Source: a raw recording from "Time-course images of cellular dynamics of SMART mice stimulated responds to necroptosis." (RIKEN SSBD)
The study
The authors image primary peritoneal macrophages and embryonic fibroblasts from transgenic mice expressing SMART, an ECFP/Ypet FRET sensor built on an MLKL fragment. Its FRET/CFP ratio reports RIPK3-MLKL activation. The collection covers untreated cells, several cell-death stimuli, a RIPK3 inhibitor, and Ripk3 or Mlkl knockouts.

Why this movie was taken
It is the RIPK3-inhibitor condition, to be compared with untreated MEFs and with TNF + BV6 + zVAD alone. Wild-type MEFs, probably primed with IFN-beta, received 10 ng/mL TNF, 0.5 uM BV6 (IAP inhibitor), 20 uM zVAD (caspase inhibitor) and 5 uM GSK'872 (RIPK3 inhibitor). When these were added relative to the clip is unknown. Widefield, 60x oil, 37 C; small crop, 0.107 um/pixel after 2x enlargement. 30 frames, nominally 5 min apart (0 to 145 min, no timestamps), excerpted from 60 frames. Left: summed CFP + FRET fluorescence. Right: ratio relative to the start of the clip, from blue (0.8 or less) through cyan, green and yellow to red (1.4 or more). Hue is unreliable in dim areas and at moving edges; bleaching is not corrected.

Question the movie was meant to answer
With the RIPK3 inhibitor present, does the SMART ratio change over time, and what happens to the cells' shape and integrity?

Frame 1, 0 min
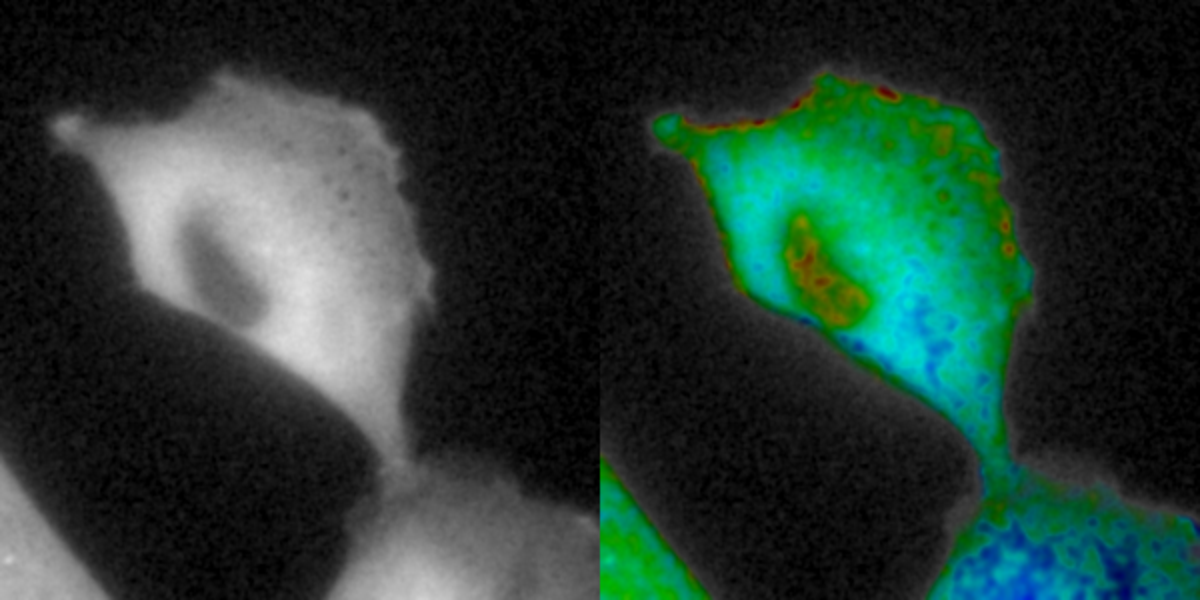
These are mouse embryonic fibroblasts carrying SMART, in which a fragment of MLKL sits between ECFP and Ypet so that a change in its conformation alters FRET. From other work, TNF receptor signalling normally favours survival. BV6 removes the IAPs that hold RIPK1 in that pathway, and zVAD blocks caspase-8, which would otherwise drive apoptosis and restrain necroptosis. RIPK1 can then engage RIPK3, which phosphorylates MLKL; MLKL oligomerises and permeabilises the plasma membrane. GSK'872 blocks RIPK3 kinase activity, so the movie asks whether the sensor stays quiet and the cell stays whole when that one step is removed.

For now the central fibroblast looks intact and adherent. It spreads a broad, thin lamella with an irregular, ruffle-like margin, and narrows to a tail that meets a neighbouring cell. SMART fills the cytoplasm but is largely excluded from the oval nucleus, and small dark spots in the lamella are probably vesicles that exclude it too. There is no swelling, ballooning or loss of cytosolic sensor. The cytoplasmic ratio is low to intermediate, lower still in the neighbour below; this is the baseline, not evidence of inhibition. The nucleus reads about 1.18, against about 1.06 in equally bright lamella. Dimness alone does not explain this, because equally bright cytoplasm in the neighbour reads only about 0.93, but nuclei of untreated SMART fibroblasts read high too. It is therefore a feature of resting cells, of unknown cause, and not local RIPK3 activity; the high values at the moving edges are unreliable.

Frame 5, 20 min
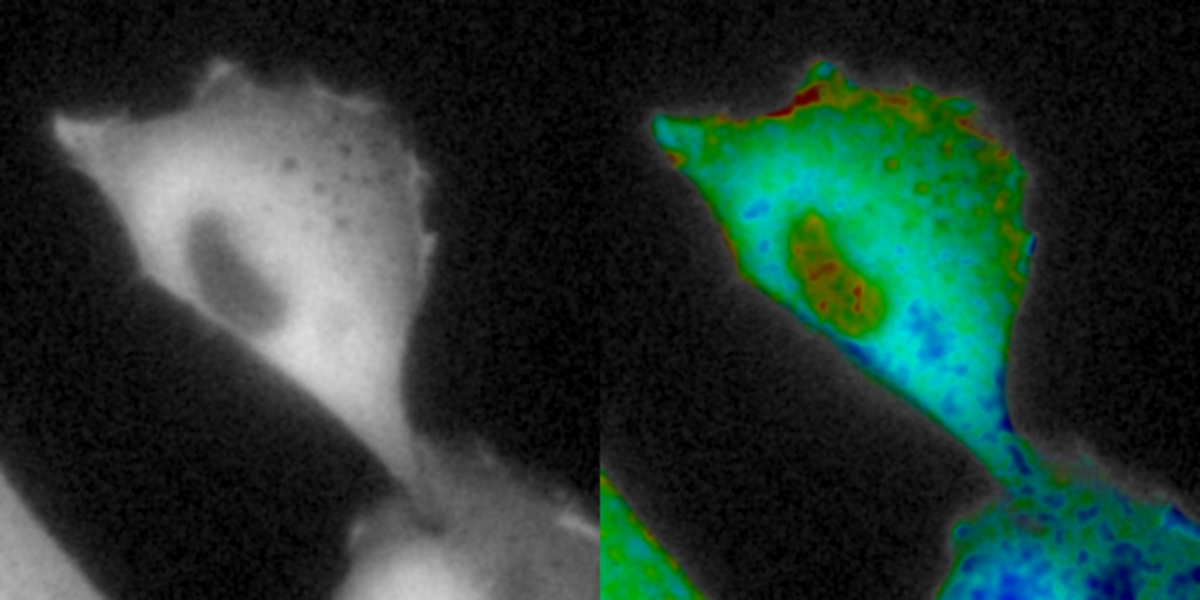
The fibroblast is still behaving as a living, motile cell, with no sign that the RIPK3-MLKL step has been engaged. The SMART ratio across the cytoplasm stays in the same low-to-intermediate range, and the neighbour below remains lower. That fits GSK'872 holding RIPK3 inactive, but 20 minutes could also fall within the lag before necroptosis, so it does not yet show inhibition.

The margin of the lamella keeps remodelling: small ruffles rise and fold at different places from one time point to the next, which probably reflects continued actin turnover and needs energy and an intact membrane. The tail lengthens over or along the neighbour, broadening at the contact before tapering to a point by 20 min, while the nucleus shifts slightly tailward. The sensor-excluding vesicles behind the ruffling edge become more numerous and distinct; they may be macropinosomes, though a focus change could contribute. The cell neither rounds nor swells, and it keeps its cytosolic sensor.

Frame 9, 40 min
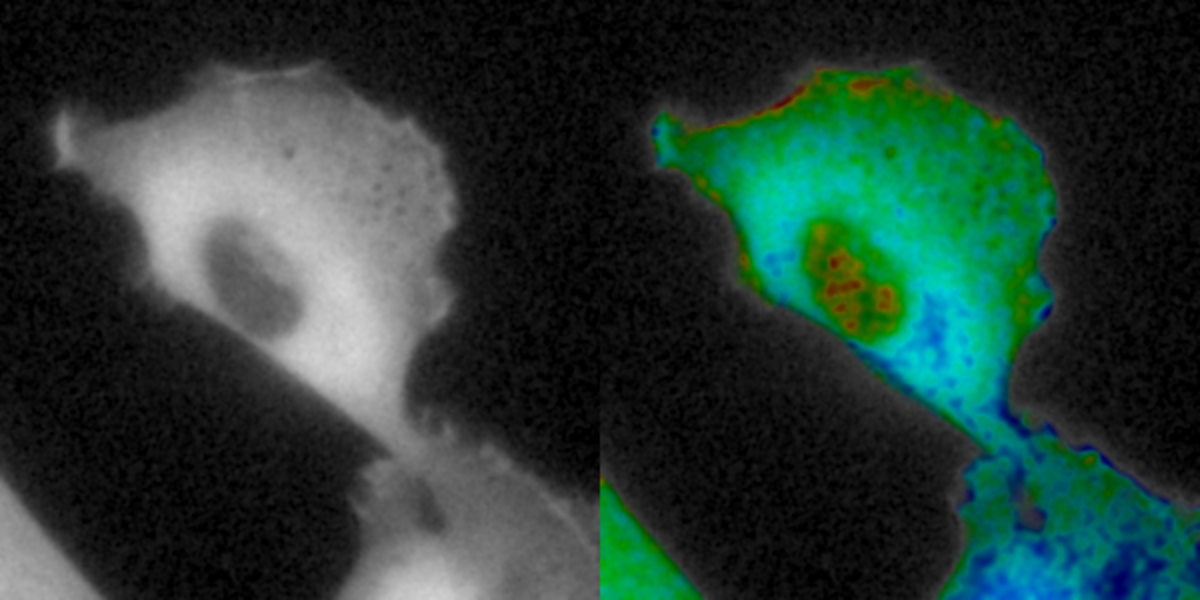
The fibroblast is still alive and now repositions its protrusions, with no sign of the RIPK3-MLKL step engaging. The lamella advances on the side facing away from the nucleus, where small ruffles at 25 to 30 min give way to a wider, scalloped margin by 40 min. The opposite corner thins into a stalk ending in a fold, and a small protrusion beside the nucleus at 25 min is withdrawn by 30 min. Gaining ground on one side while pulling back elsewhere suggests coordinated actin assembly and contractility, rather than the whole-cell retraction and rounding that fibroblasts show in the companion movie without GSK'872.

The nucleus broadens and shifts slightly toward the advancing side, probably following the shape change; it still excludes SMART. The SMART ratio in the thick cytoplasm stays near baseline. The lamella reads higher, by about 0.08, but it did so from the start and does not rise over this interval (about 1.07 at 20 min, 1.05 at 40 min), so the offset goes with thin cytoplasm and is not activation. The sensor-excluding vesicles vary in number and position without accumulating, so the earlier increase was probably ordinary turnover or focus.

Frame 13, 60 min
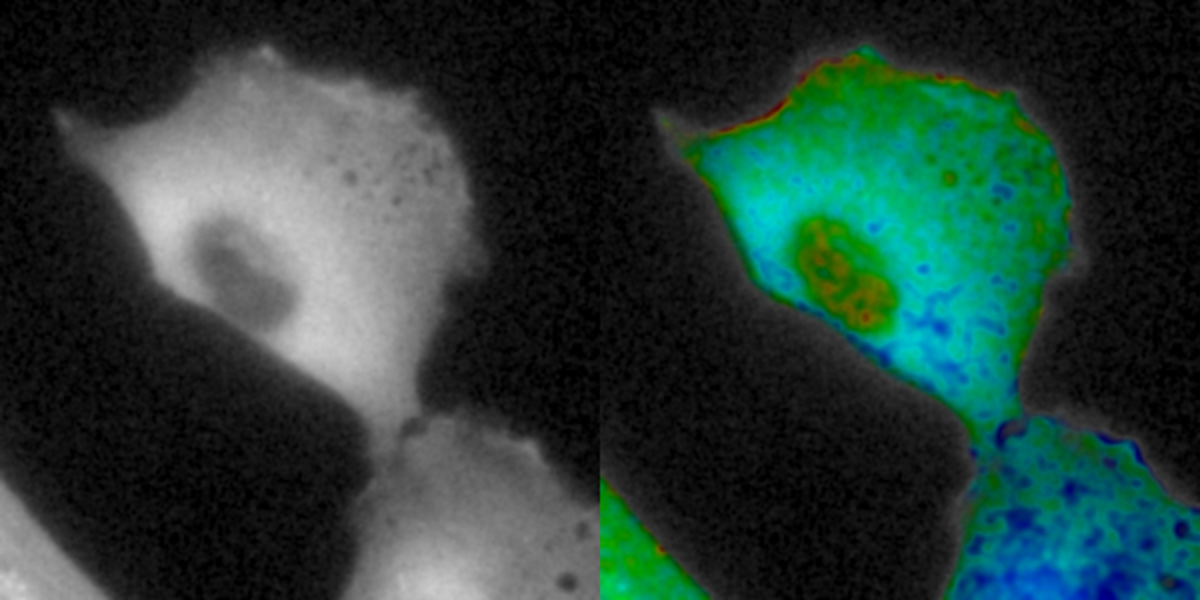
The fibroblast keeps cycling its protrusions, and the RIPK3-MLKL step still shows no sign of engaging. A thin veil of lamella spreads from the side facing away from the nucleus at 45 min and is largely gone by 50 min, yet that margin ends slightly further out, so some of the extension probably gained adhesion. The opposite corner turns from a folded stalk into a tapered point. The neighbour also ruffles, extending and withdrawing its margin beside the tail, and the two cells stay in contact.

Sensor-excluding vesicles almost disappear at 50 min, when focus may have shifted. A larger one, about 2 µm wide, appears at 55 min; a smaller one slightly further inward at 60 min could be the same vesicle. Shrinkage and inward movement would suit a macropinosome, but five-minute sampling cannot confirm its identity.

The cytoplasmic SMART ratio stays flat and the neighbour's remains low. Both cells retain sensor without ballooning, consistent with RIPK3 inhibition, although the unknown dosing time still leaves a lag possible.

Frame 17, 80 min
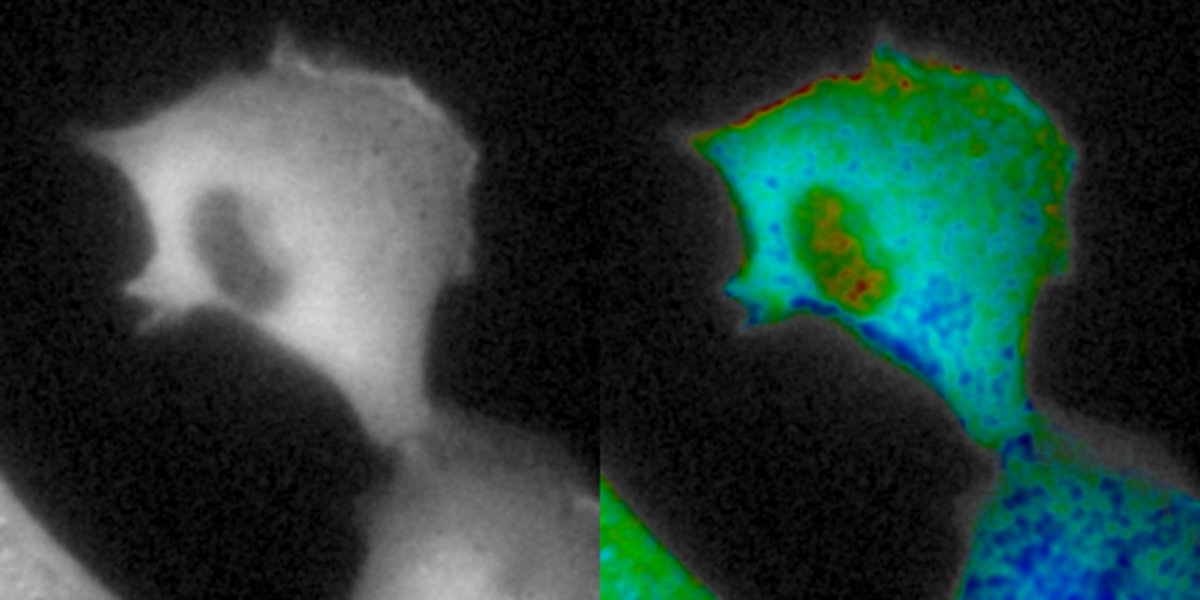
The fibroblast again sends out a protrusion from the corner beside the nucleus, a site that has already put out short-lived ones (at 25 and 45 min), still with no sign that RIPK3-MLKL signalling has engaged. A small spur there at 75 min becomes a forked protrusion by 80 min, while the edge between it and the tapered corner changes from nearly straight to a concave arc. Local actin assembly probably drives the spur, and the arc suggests contractile tension between two adhesive points, though adhesions are not labelled.

The nucleus narrows by 70 min and turns more upright, probably reshaped by cytoskeletal forces or a slight tilt; it does not shrink progressively. The tail puts out small ruffles over the neighbour at 70 min and ends bluntly by 80 min, while the neighbour spreads a thin veil beside it.

SMART's cytoplasmic ratio stays near baseline in the fibroblast and low in the neighbour. A third cell at the edge of view reads higher but does not rise. Sensor retention and continued remodelling argue against membrane rupture.

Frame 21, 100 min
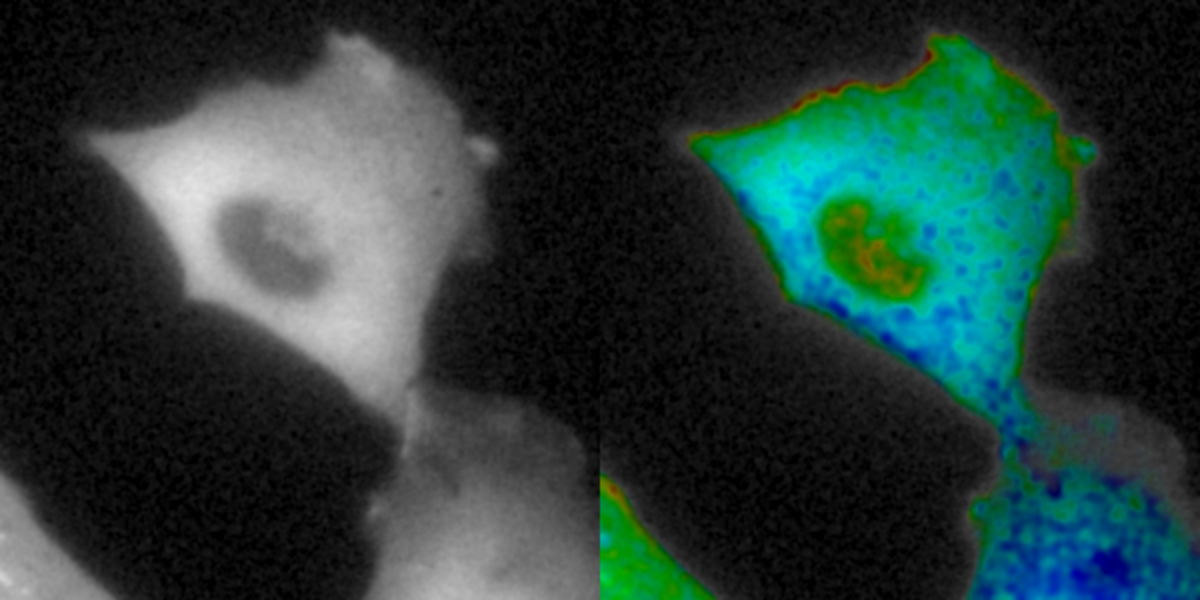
The fibroblast abandons its newest protrusion and consolidates its shape, with no sign of RIPK3-MLKL activation. The forked spur beside the nucleus collapses by 85 min, so it was a short-lived probe. It leaves a blunt corner that stays put, probably anchored by adhesions, and the concave edge beside it becomes nearly straight by 100 min. The opposite corner extends a small ruffled tip at 90 min and withdraws it by 95 min. Many small ruffles along the lamella give way to one broader lobe.

The nucleus shifts inward and turns, and a notch deepens on its lamella-facing side at 95 to 100 min. Cytoskeletal or organelle pressure could indent it, or cytoplasm could overlap it; the nucleus shows no progressive condensation or fragmentation.

The tail draws into a thin strand over the neighbour, which spreads a wide veil beside it. Both cells keep their sensor and a flat or slightly lower SMART ratio. Continued quiet fits RIPK3 inhibition, but needs the uninhibited comparison.

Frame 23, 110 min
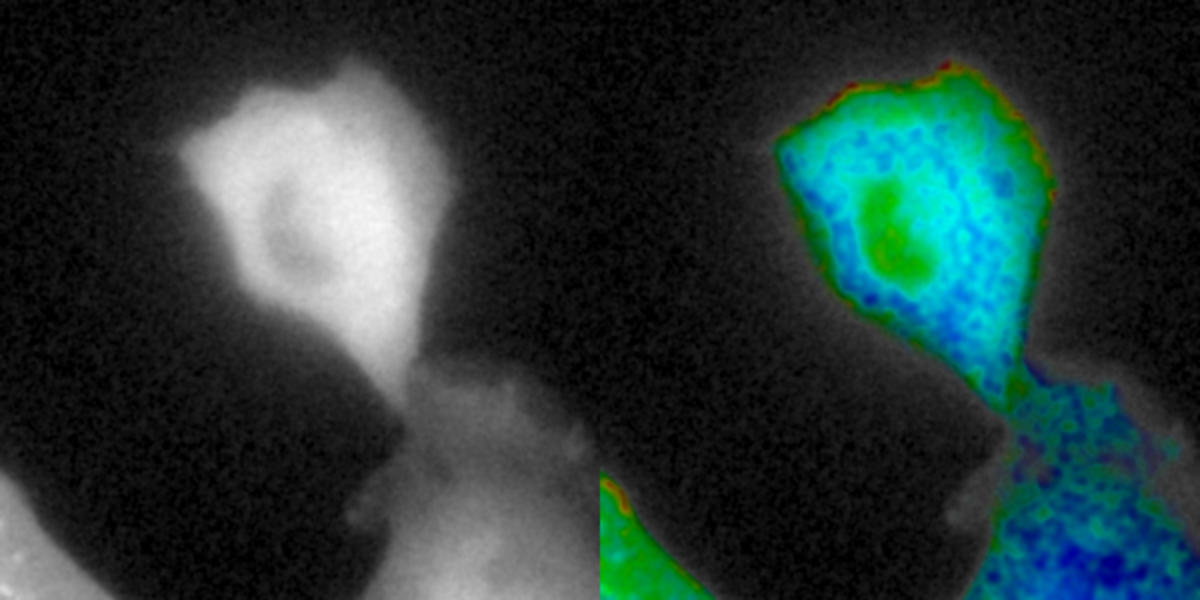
The fibroblast now contracts its whole spread body, the largest shape change so far, yet SMART still reports no activation. The blunt corner beside the nucleus lets go first, leaving a nearly straight edge by 105 min, so any anchorage suggested earlier was temporary. The lamella also draws in, and by 110 min the tapered corner has pulled back, leaving a faint thread that is probably a retraction fibre. The well-filled part of the cell loses over a quarter of its area in these 10 min. Actomyosin tension outpacing adhesion would explain this.

The smaller footprint, brighter SMART signal and blurred, fainter nucleus fit a cell becoming thicker, with more cytoplasm above or below the nucleus; defocus may add to the blur. Shape alone does not exclude necroptosis: in the companion movie without GSK'872 a dying fibroblast also retracts and brightens, but there the ratio climbs by about 0.1 during the retraction. Here it stays near baseline, and sensor retention argues against rupture. Ordinary retraction, early mitotic rounding or stress-related shrinkage remain possible; no blebbing or nuclear fragmentation is visible.

The neighbour remains low and extends ruffles on both sides of the contact, so it does not share the retraction.

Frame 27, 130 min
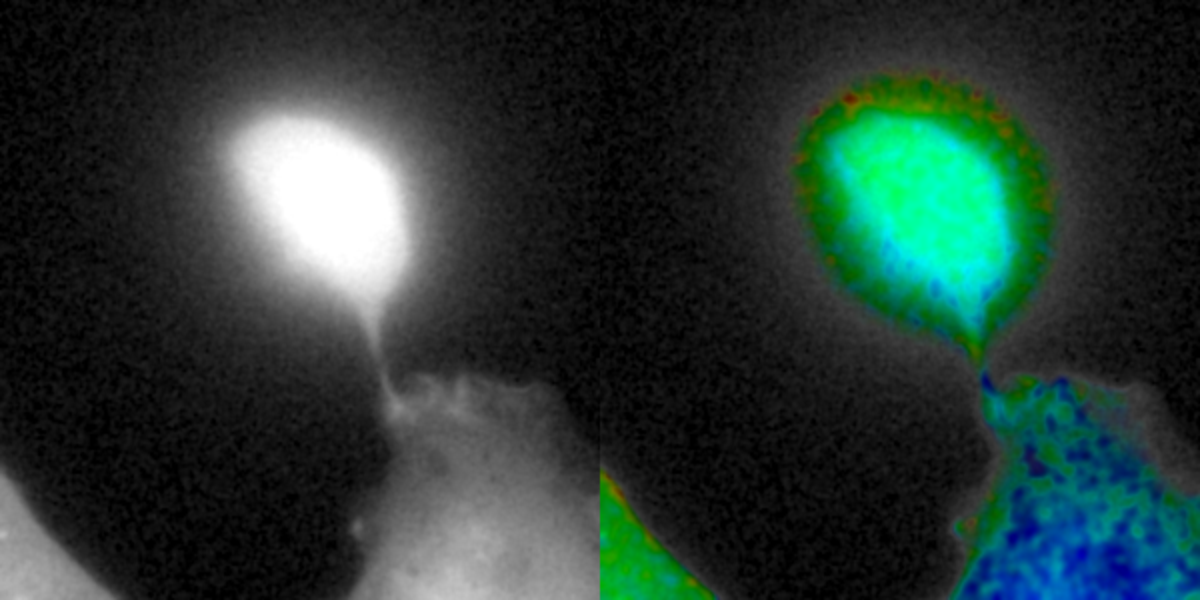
The fibroblast goes from contracting to a compact, rounded-up oval, a global loss of spreading. The lamella collapses fastest by 115 min. The fibre at the tapered corner then shortens and is gone by 130 min, while the tail thins to a thread still tethered to the neighbour. Cortical tension and loss of adhesion would gather cytoplasm into a thicker body, explaining the much brighter SMART signal; the surrounding halo is out-of-focus light, not leaked sensor.

The nuclear exclusion zone vanishes by 115 min, either buried under thick cytoplasm or lost through nuclear envelope breakdown. The body then lengthens a little, from about 1.3 times longer than wide at 115 to 120 min to about 1.4 to 1.5 at 130 min, as a cell entering anaphase might. Mitotic rounding is therefore a good candidate, but no chromosomes are labelled, and stress-related detachment or another form of death remains possible.

SMART's ratio rises by about 0.04, mostly by 115 min with a slow creep afterwards, and so only regains roughly its value at 0 min. A dying fibroblast in the companion movie without GSK'872 rises by about 0.2 as it rounds. The small rise also appears in parts of the cell below display saturation, so clipping does not explain it; thickness, mixing of nuclear with cytoplasmic sensor or weak activation could. Retained sensor argues against rupture. The neighbour stays low and keeps ruffling.

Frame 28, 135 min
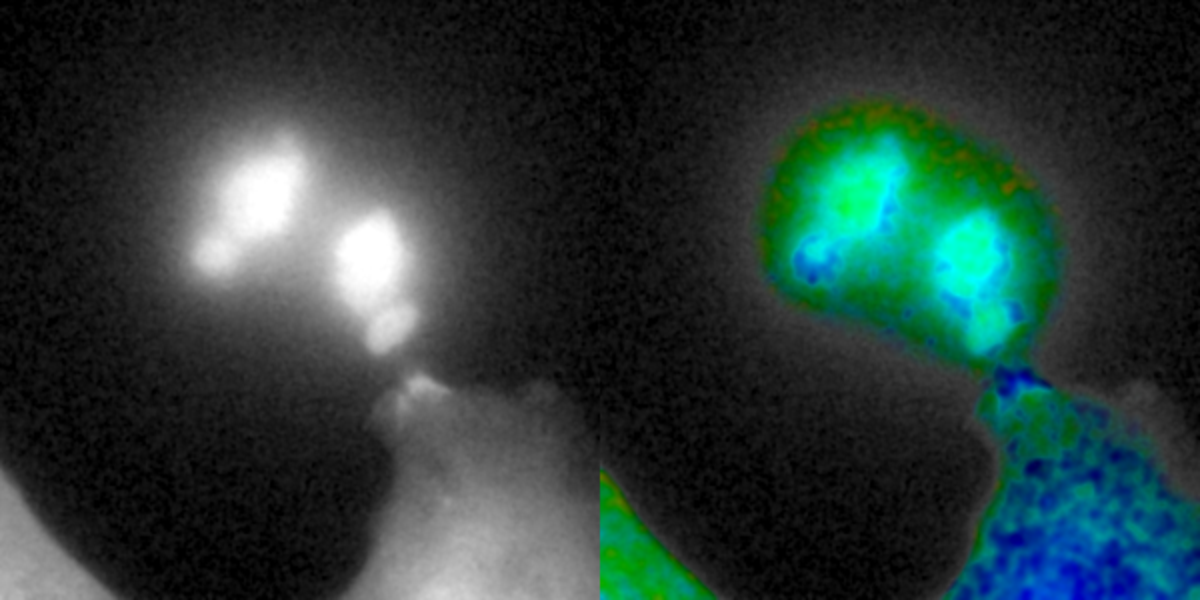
The rounded fibroblast has split into two similar compact bodies, most simply explained by cytokinesis. An actomyosin ring probably cleaved the cell across its long axis after the preceding rounding, leaving bodies whose centres lie about 14 µm apart. Each body carries one smaller lobe, probably a bleb of the kind dividing cells often form as cortical tension shifts. This makes the earlier retraction and loss of the nuclear exclusion zone more likely to have been mitotic entry than stress. Apoptotic-like fragmentation is less likely, since zVAD should suppress the caspases that drive it, but it is not excluded: there is no chromosome label, five-minute sampling misses the furrow, and glare between the bodies could hide a bridge.

The tether to the neighbour is no longer continuous; a bright tip on the neighbour may be its remnant or a new ruffle.

SMART remains concentrated in both bodies, arguing against membrane rupture. Its ratio does not rise and is slightly lower in places than at 130 min, so the modest earlier increase did not progress to strong activation. The neighbour stays low and intact. This fits RIPK3 inhibition without proving it.

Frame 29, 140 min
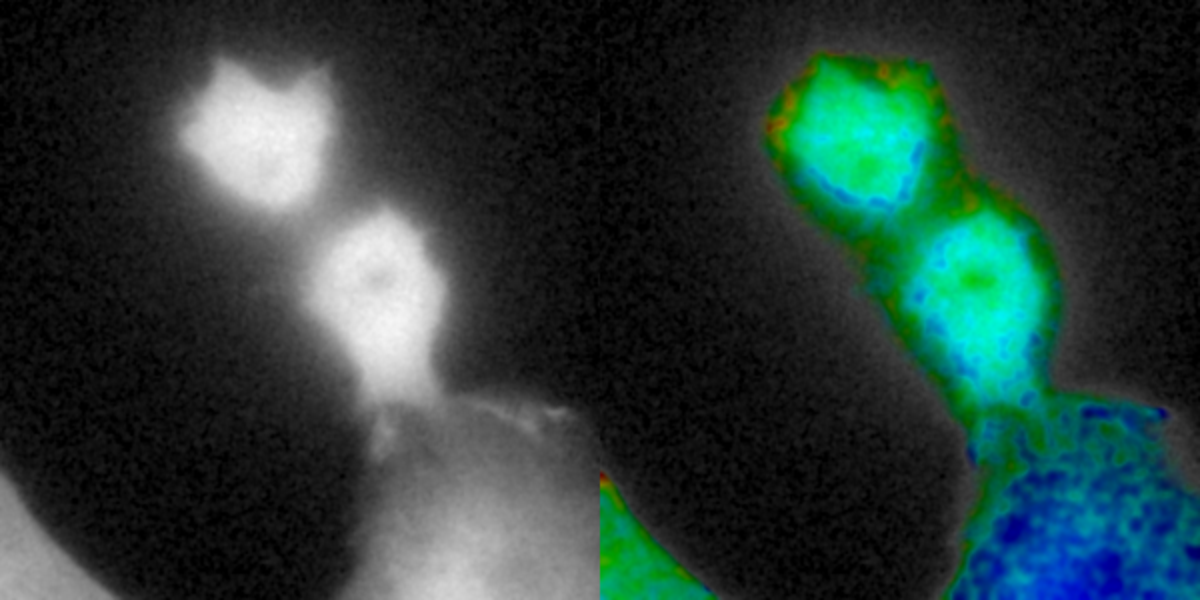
The two bodies are behaving like living daughter cells leaving mitosis, which strengthens cytokinesis over the apoptotic-like fragmentation left open at 135 min. Both flatten and re-spread within five minutes, probably as cortical tension relaxes and actin and adhesions rebuild. The far daughter pushes out pointed corners with a concave edge between two of them, while the near one extends a broad foot onto or against the neighbour. Their small lobes are no longer distinct, as expected if they were blebs that were drawn back in. The daughters also move apart, though haze between them could still hide a midbody bridge.

SMART dims as the cells thin, but both remain brighter than the neighbour, so this is redistribution rather than leakage. A small sensor-poor spot in the near daughter could be a re-forming nucleus partly covered by cytoplasm, or a vesicle.

The ratio stays low to intermediate in both daughters and low in the ruffling neighbour. Re-spreading without activation or rupture fits RIPK3 inhibition.

